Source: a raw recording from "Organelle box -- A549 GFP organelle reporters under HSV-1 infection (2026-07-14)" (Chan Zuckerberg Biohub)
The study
Live A549 human lung adenocarcinoma cells, each well carrying one GFP-tagged organelle marker, are left uninfected or given mCherry-tagged herpes simplex virus 1 (HSV-1) at MOI 3 and filmed on a spinning-disk confocal. With this marker there are 32 infected fields (wells C4, D4) and 18 uninfected fields (wells A4, B4).

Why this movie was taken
It is one field of a systematic collection, an infected one from well C4, and was not chosen for what it shows. Top left: GFP-tagged MAP1LC3B, a marker for autophagosomes (maximum projection, which may not span the cells' whole depth). Top right: label-free phase, one plane. Bottom left: the virus's mCherry, which fills infected cells, one plane. Bottom right: Hoechst (DNA), one plane. Seven frames, at 0, 3, 6, 9, 12, 15 and 18 h after virus was added; 0.351 µm per pixel. Cells can move, divide or detach unseen between frames. Fluorescence is shown with gamma 0.7 and fixed contrast; the brightest parts can saturate. There is no correction for bleaching, drift or focus. Fields of one well may overlap and are not independent replicates.

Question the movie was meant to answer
Do the MAP1LC3B signal, cell shape, nuclei and viral mCherry change over 18 h after HSV-1 is added, and if so when and in which cells?

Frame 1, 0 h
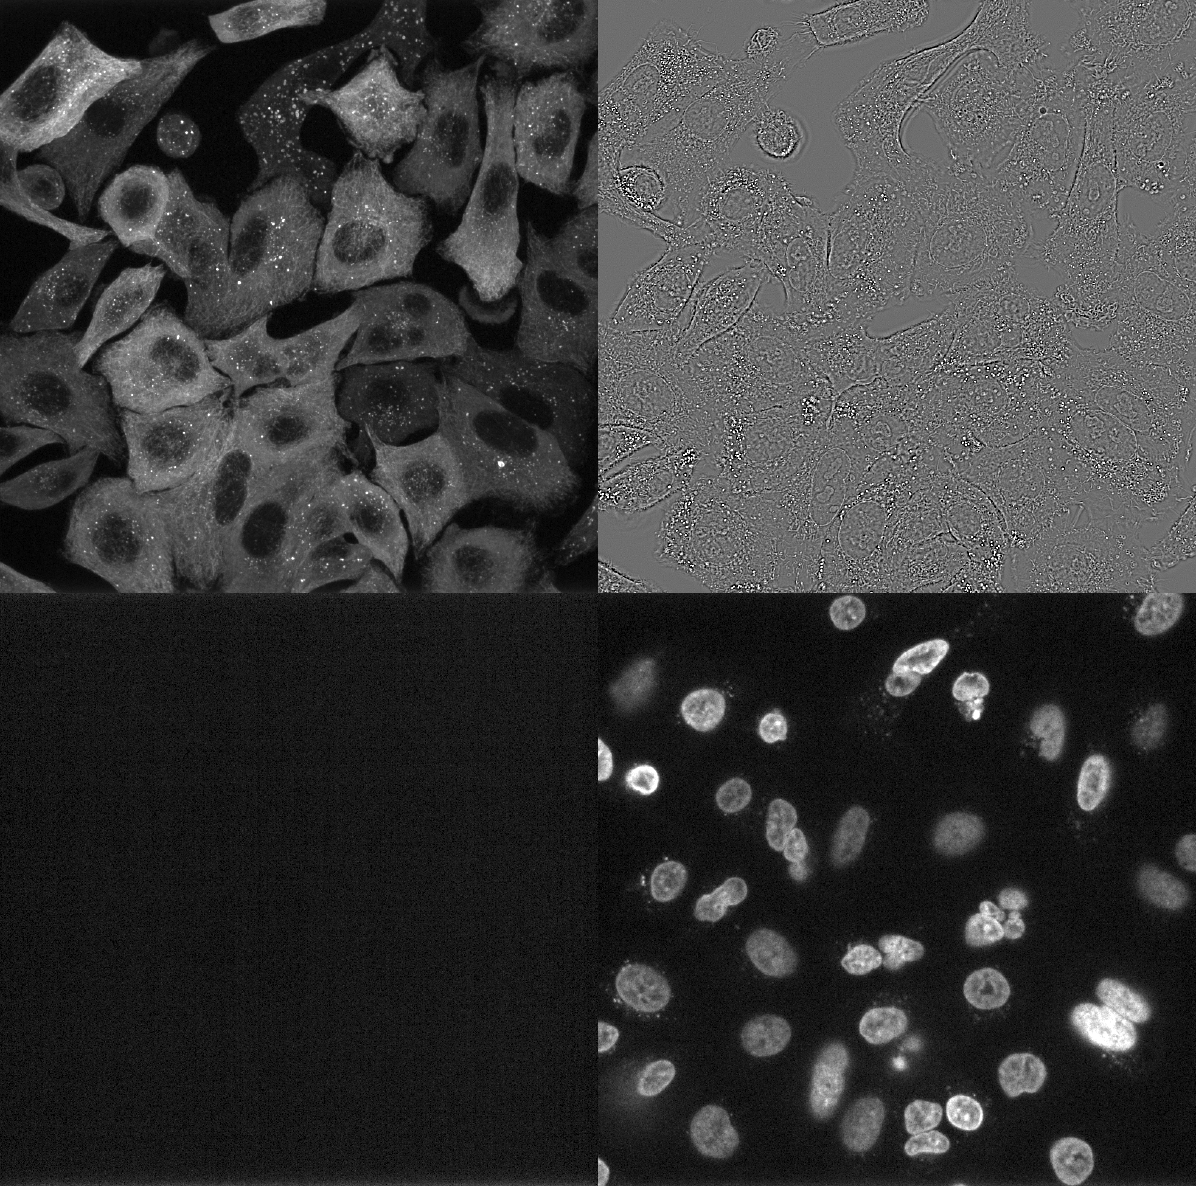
These A549 lung carcinoma cells form a loosely confluent epithelial sheet and carry GFP-MAP1LC3B, a reporter of autophagy. Normally LC3B is mostly soluble in the cytosol; when autophagy runs, it is conjugated to phosphatidylethanolamine on forming autophagosome membranes and concentrates into puncta, which are lost as autophagosomes fuse with lysosomes. Puncta therefore reflect the balance between formation and clearance, not flux itself. The experiment asks how HSV-1 disturbs this balance. In other work, viral ICP34.5 binds Beclin 1 and restrains autophagy, while HSV-1 replicates its DNA in nuclear compartments that displace host chromatin.

At 0 h the virus has just been added, and no cell yet makes detectable mCherry, as expected before viral gene expression. Most cells are spread and in contact, with diffuse cytosolic LC3B, dimmer nuclei and scattered puncta, consistent with basal autophagy. Cells differ widely: one dim, spread cell near the top holds many puncta, while others are brighter and more uniform, probably reflecting variable reporter expression as well as autophagic state.

Several nuclei are already lobed or fragmented and a few cells are round, too early to blame on infection. They probably reflect genomic instability, earlier mitotic errors or stress, so later nuclear changes must be judged against this baseline.

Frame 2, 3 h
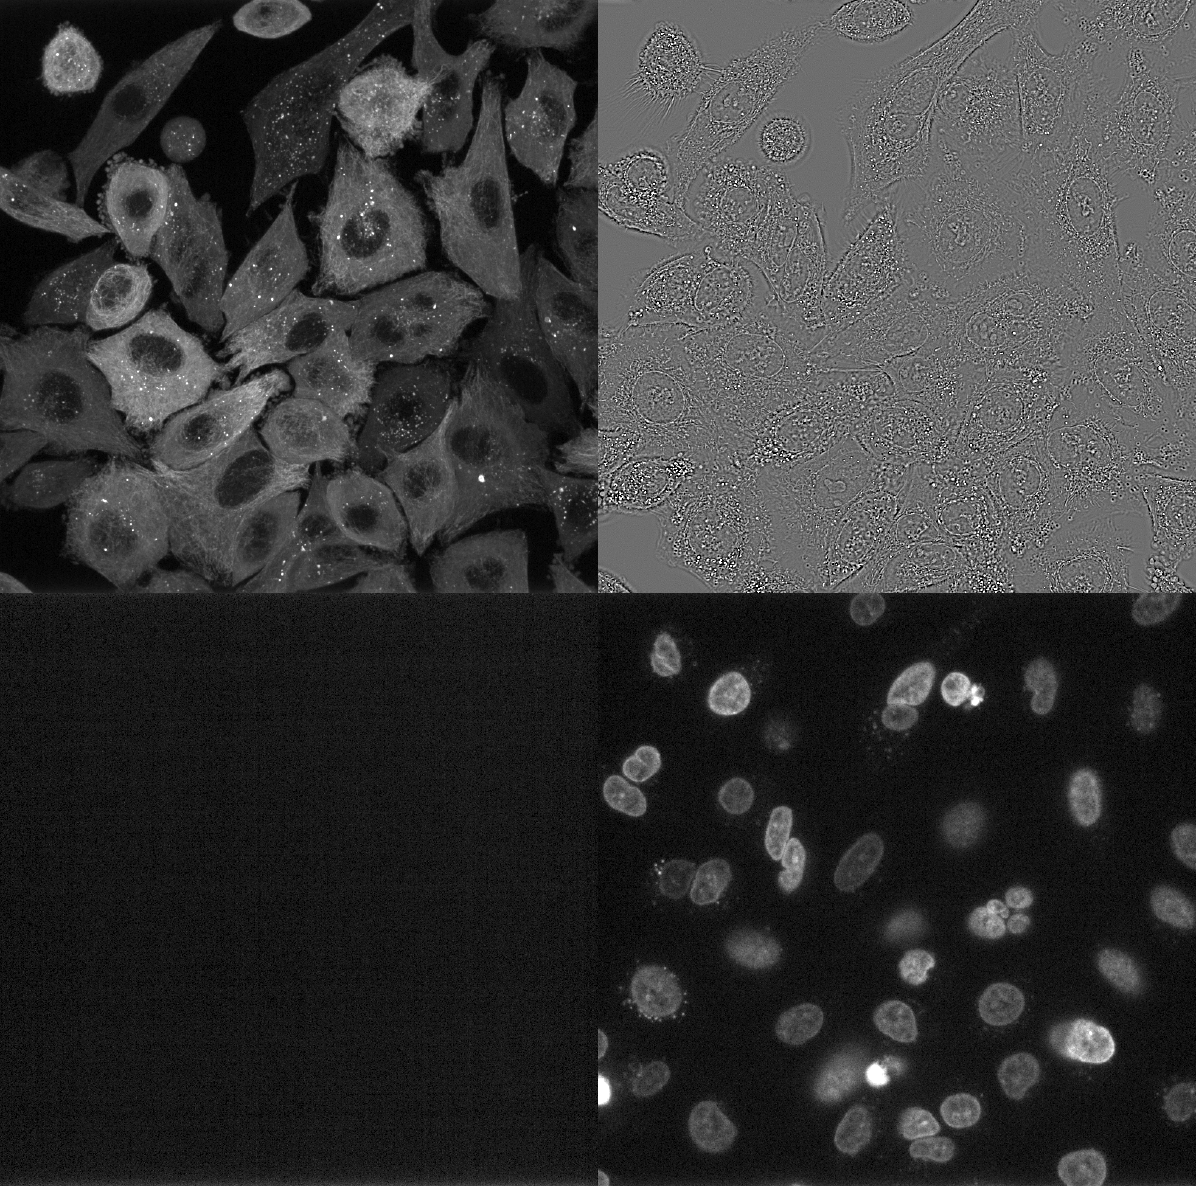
Infection, if under way, is still in its silent phase. No cell shows detectable mCherry at 3 h, although in other work HSV-1 delivers its genome and starts immediate-early transcription within this time, and a fluorescent protein must also accumulate and mature. The frames cannot yet say which cells are infected.

The autophagy reporter shows no sheet-wide shift. The dim cell near the top keeps its scattered LC3B puncta, while a large central cell now has bright puncta clustered beside its nucleus, a local change that could reflect slower clearance as well as more formation.

The cells mainly move and reshape. The bright spread cell at the upper left seems to have rounded up, leaving thin retraction fibres; its smaller, creased nucleus shows no mitotic chromosomes, so it is probably detaching locally or migrating rather than dividing. The multi-lobed nucleus right of centre persists, supporting a defect that predates infection. Many nuclei stain more weakly. Nuclei in uninfected fields do not dim over the same hours, so bleaching alone is a poor explanation; focus, or an early change in the infected wells, remains possible.

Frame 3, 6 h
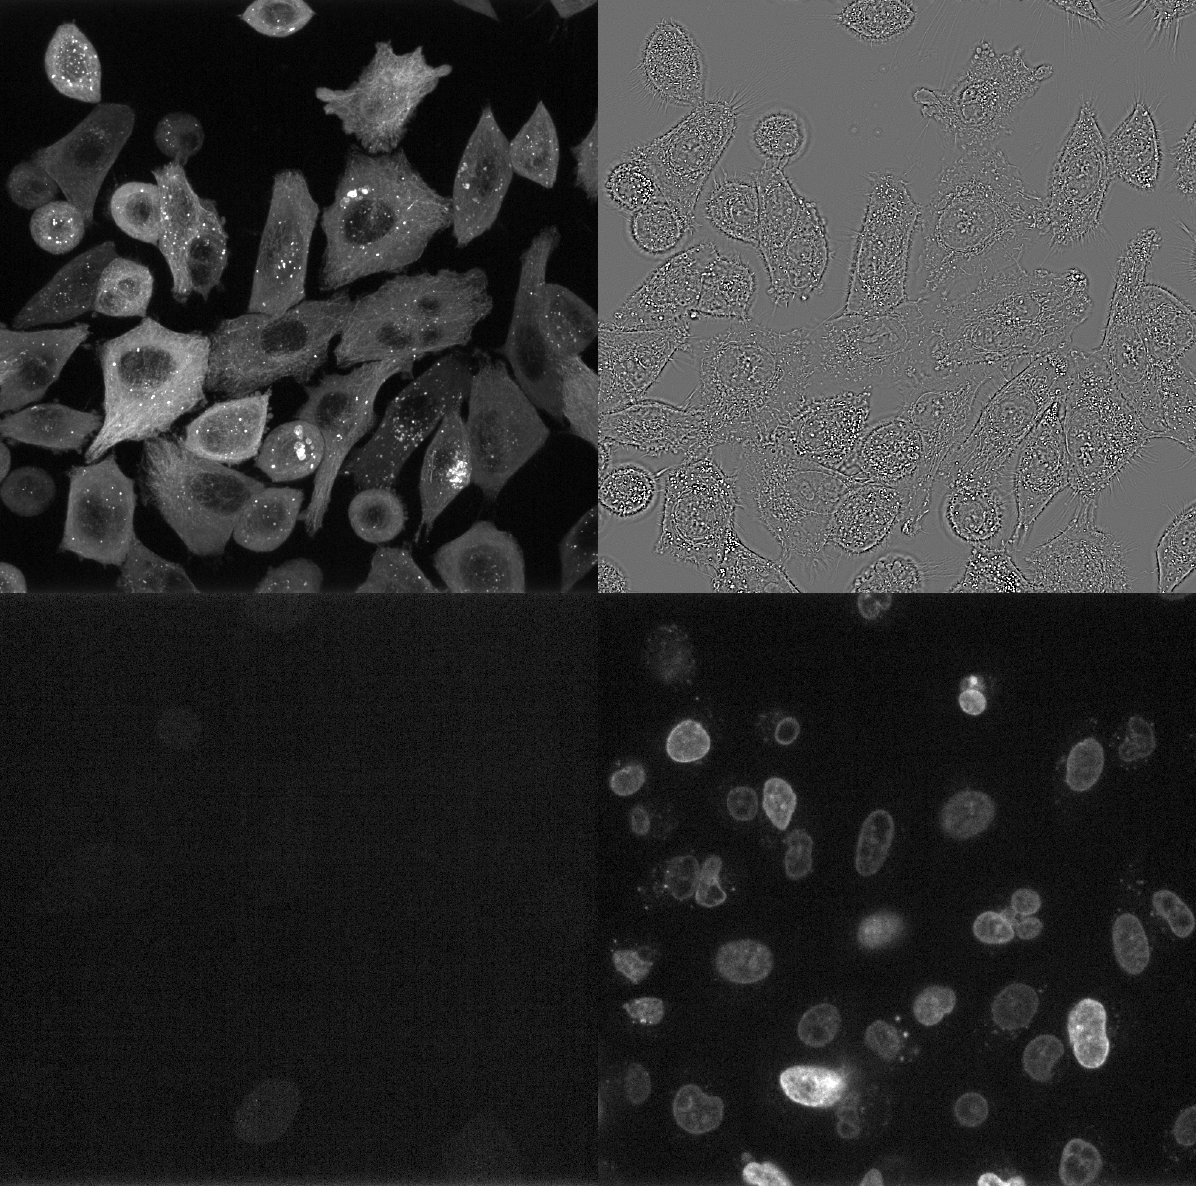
Infection is probably entering its productive phase: viral mCherry first rises above background, very faintly, in about half a dozen cells, clearest in the round cell near the upper left and a compact cell near the bottom. The round cell was already round at 0 h, so infection did not cause its shape. Its small nucleus now has a bright DNA rim and a dark interior, suggestive of viral chromatin displacement, but it was out of focus at 3 h and other nuclei already had rims.

Cells across the sheet have retracted, leaving fibres: they now cover just over half of the field, down from about three quarters at 3 h. Uninfected cells in other wells spread and close gaps over the same hours, so early cytopathic loss of adhesion is likely, although most retracting cells are still mCherry-negative; they may be infected below detection or stressed. The dim, puncta-rich cell near the top is no longer identifiable.

LC3B now gathers into large bodies beside the large central cell's nucleus, in a rounded cell below it and in a slender cell farther right. None has clear mCherry, while the compact mCherry-positive cell has only small puncta. Stalled clearance or LC3 lipidation on swollen endolysosomes could produce these bodies.

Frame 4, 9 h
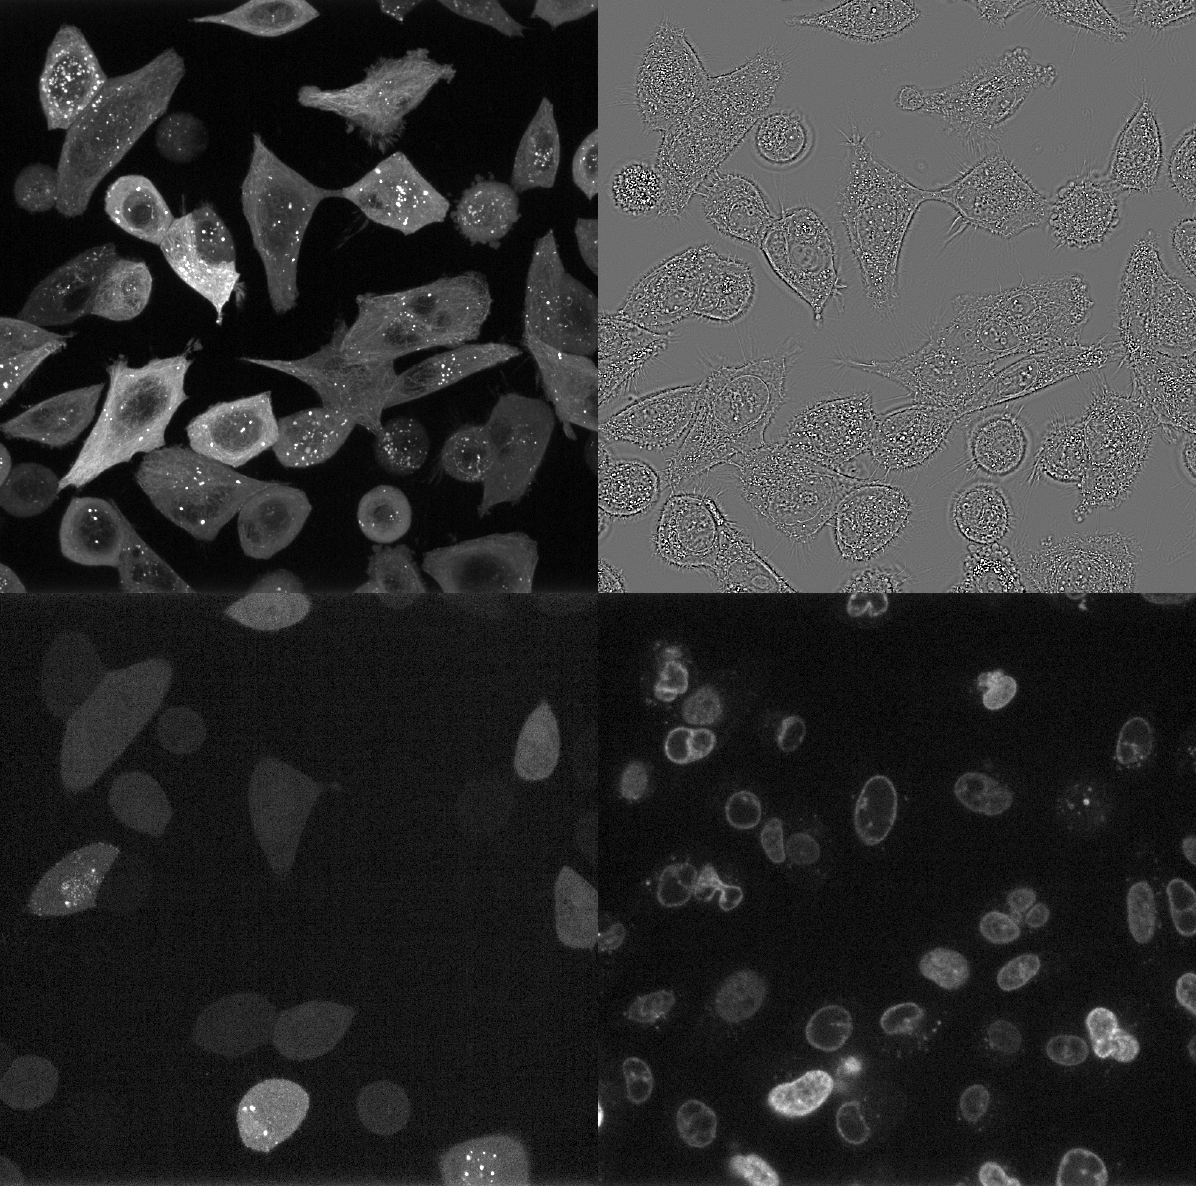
Infection has entered widespread productive expression: more than twenty cells, counting those cut by the field edge, now make viral mCherry, from barely visible to strong. The compact cell near the bottom, among the first positives, is brightest, whereas the round upper-left cell remains dim, so infections progress unevenly.

Nuclei now largely divide by mCherry. Many positive cells have a bright chromatin rim around a dim interior, as in the elongated central cell, while most clear negatives keep more evenly stained nuclei. This strengthens the earlier inference that viral replication compartments displace host chromatin, though they are not labelled here.

Autophagy does not divide so simply. The compact cell has lost most LC3B puncta, consistent with viral restraint or faster clearance, yet other positives and negatives hold many. Of the cells with large LC3B bodies at 6 h, the rounded and slender ones now show scattered puncta, so theirs was not a stable block, but the large central cell, still mCherry-negative, keeps a bright cluster. Bright mCherry spots fill part of a spindle-shaped cell near the left edge and appear in the compact cell and one at the bottom edge, mostly without matching LC3B puncta; they may be lysosomes, where acid quenches GFP more than mCherry.

Retraction continues in both classes, so within this field it does not identify infected cells.

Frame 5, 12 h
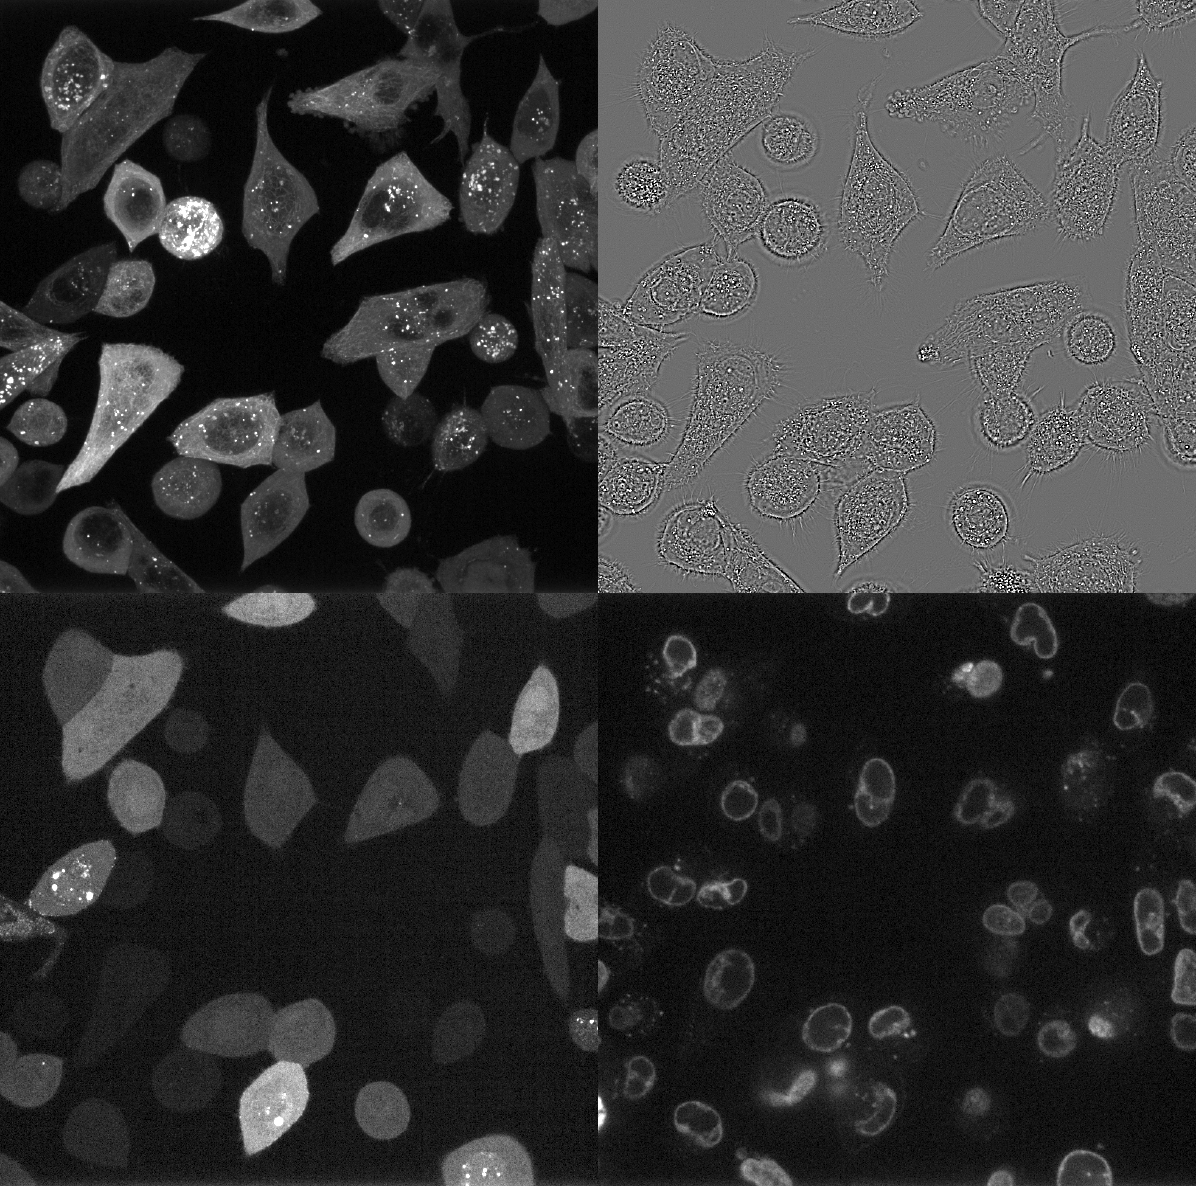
Productive infection has spread to most cells and intensified in those already expressing. The first strong cell near the bottom remains among the brightest, while many newly positive cells are faint, consistent with staggered onset rather than synchronous infection.

Two newly positive cells tighten the nuclear link. The cell right of the elongated central one, the large central cell of earlier frames, and the bright spread cell to the left had fairly even DNA at 9 h; both now show mCherry and a bright rim around a dim interior, probably chromatin displaced by viral replication. A multinucleate cell right of centre stays mCherry-negative with more even nuclei.

Many infected cells now carry abundant LC3B puncta, most dramatically a newly rounded, faintly positive cell left of the elongated central one. Bright puncta number about 11 per 1,000 µm² of cell area, against one or two in uninfected fields. Projecting a thicker cell stacks puncta, but such large bodies suggest LC3B lipidation or stalled clearance. Viral restraint therefore does not keep puncta low generally, although flux is unknown; the negative multinucleate cell has many too. Rounding is reversible: the compact cell has elongated.

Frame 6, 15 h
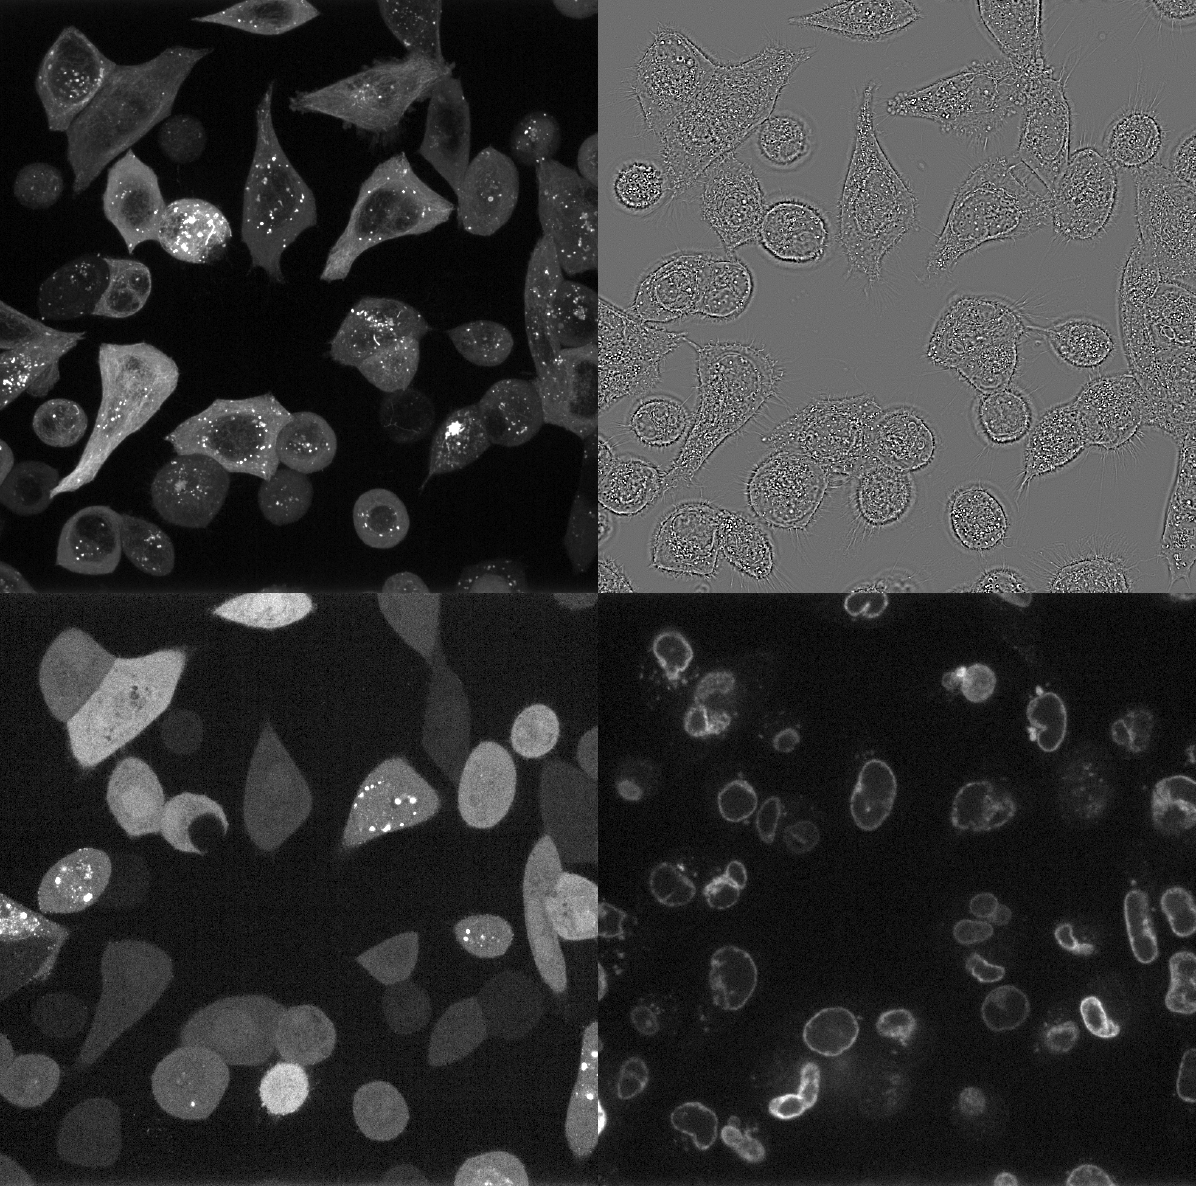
Productive infection is mainly deepening: mCherry rises in most cells already expressing it, and late starters join, as the cell just below the multinucleate one has become clearly positive, with a chromatin rim. That multinucleate cell remains mCherry-negative with more evenly stained nuclei, yet it has retracted and its LC3B puncta cluster, so neither response requires detectable viral expression.

LC3B now diverges among infected cells. The oval cell at upper right and the small one beside the multinucleate cell lose many puncta as mCherry climbs, and the cell right of the elongated central one loses its bright perinuclear cluster. The LC3B-laden rounded cell keeps large bodies despite a strong rise, and a spindle cell at lower right, probably the slender cell that held LC3B bodies at 6 h, gathers a large cluster. Clearance or viral restraint could explain the losses, stalled turnover the accumulations; some loss may reflect changed cell thickness.

Bright mCherry spots appear in the small cell and abundantly right of the elongated central cell, probably in lysosomes. The rounded cell's mCherry-free region is not a vacuole in its cytoplasm: it contains a second nucleus, separate from the rounded cell's own, where a dim neighbour has lain since 6 h. The first strong cell has rounded up.

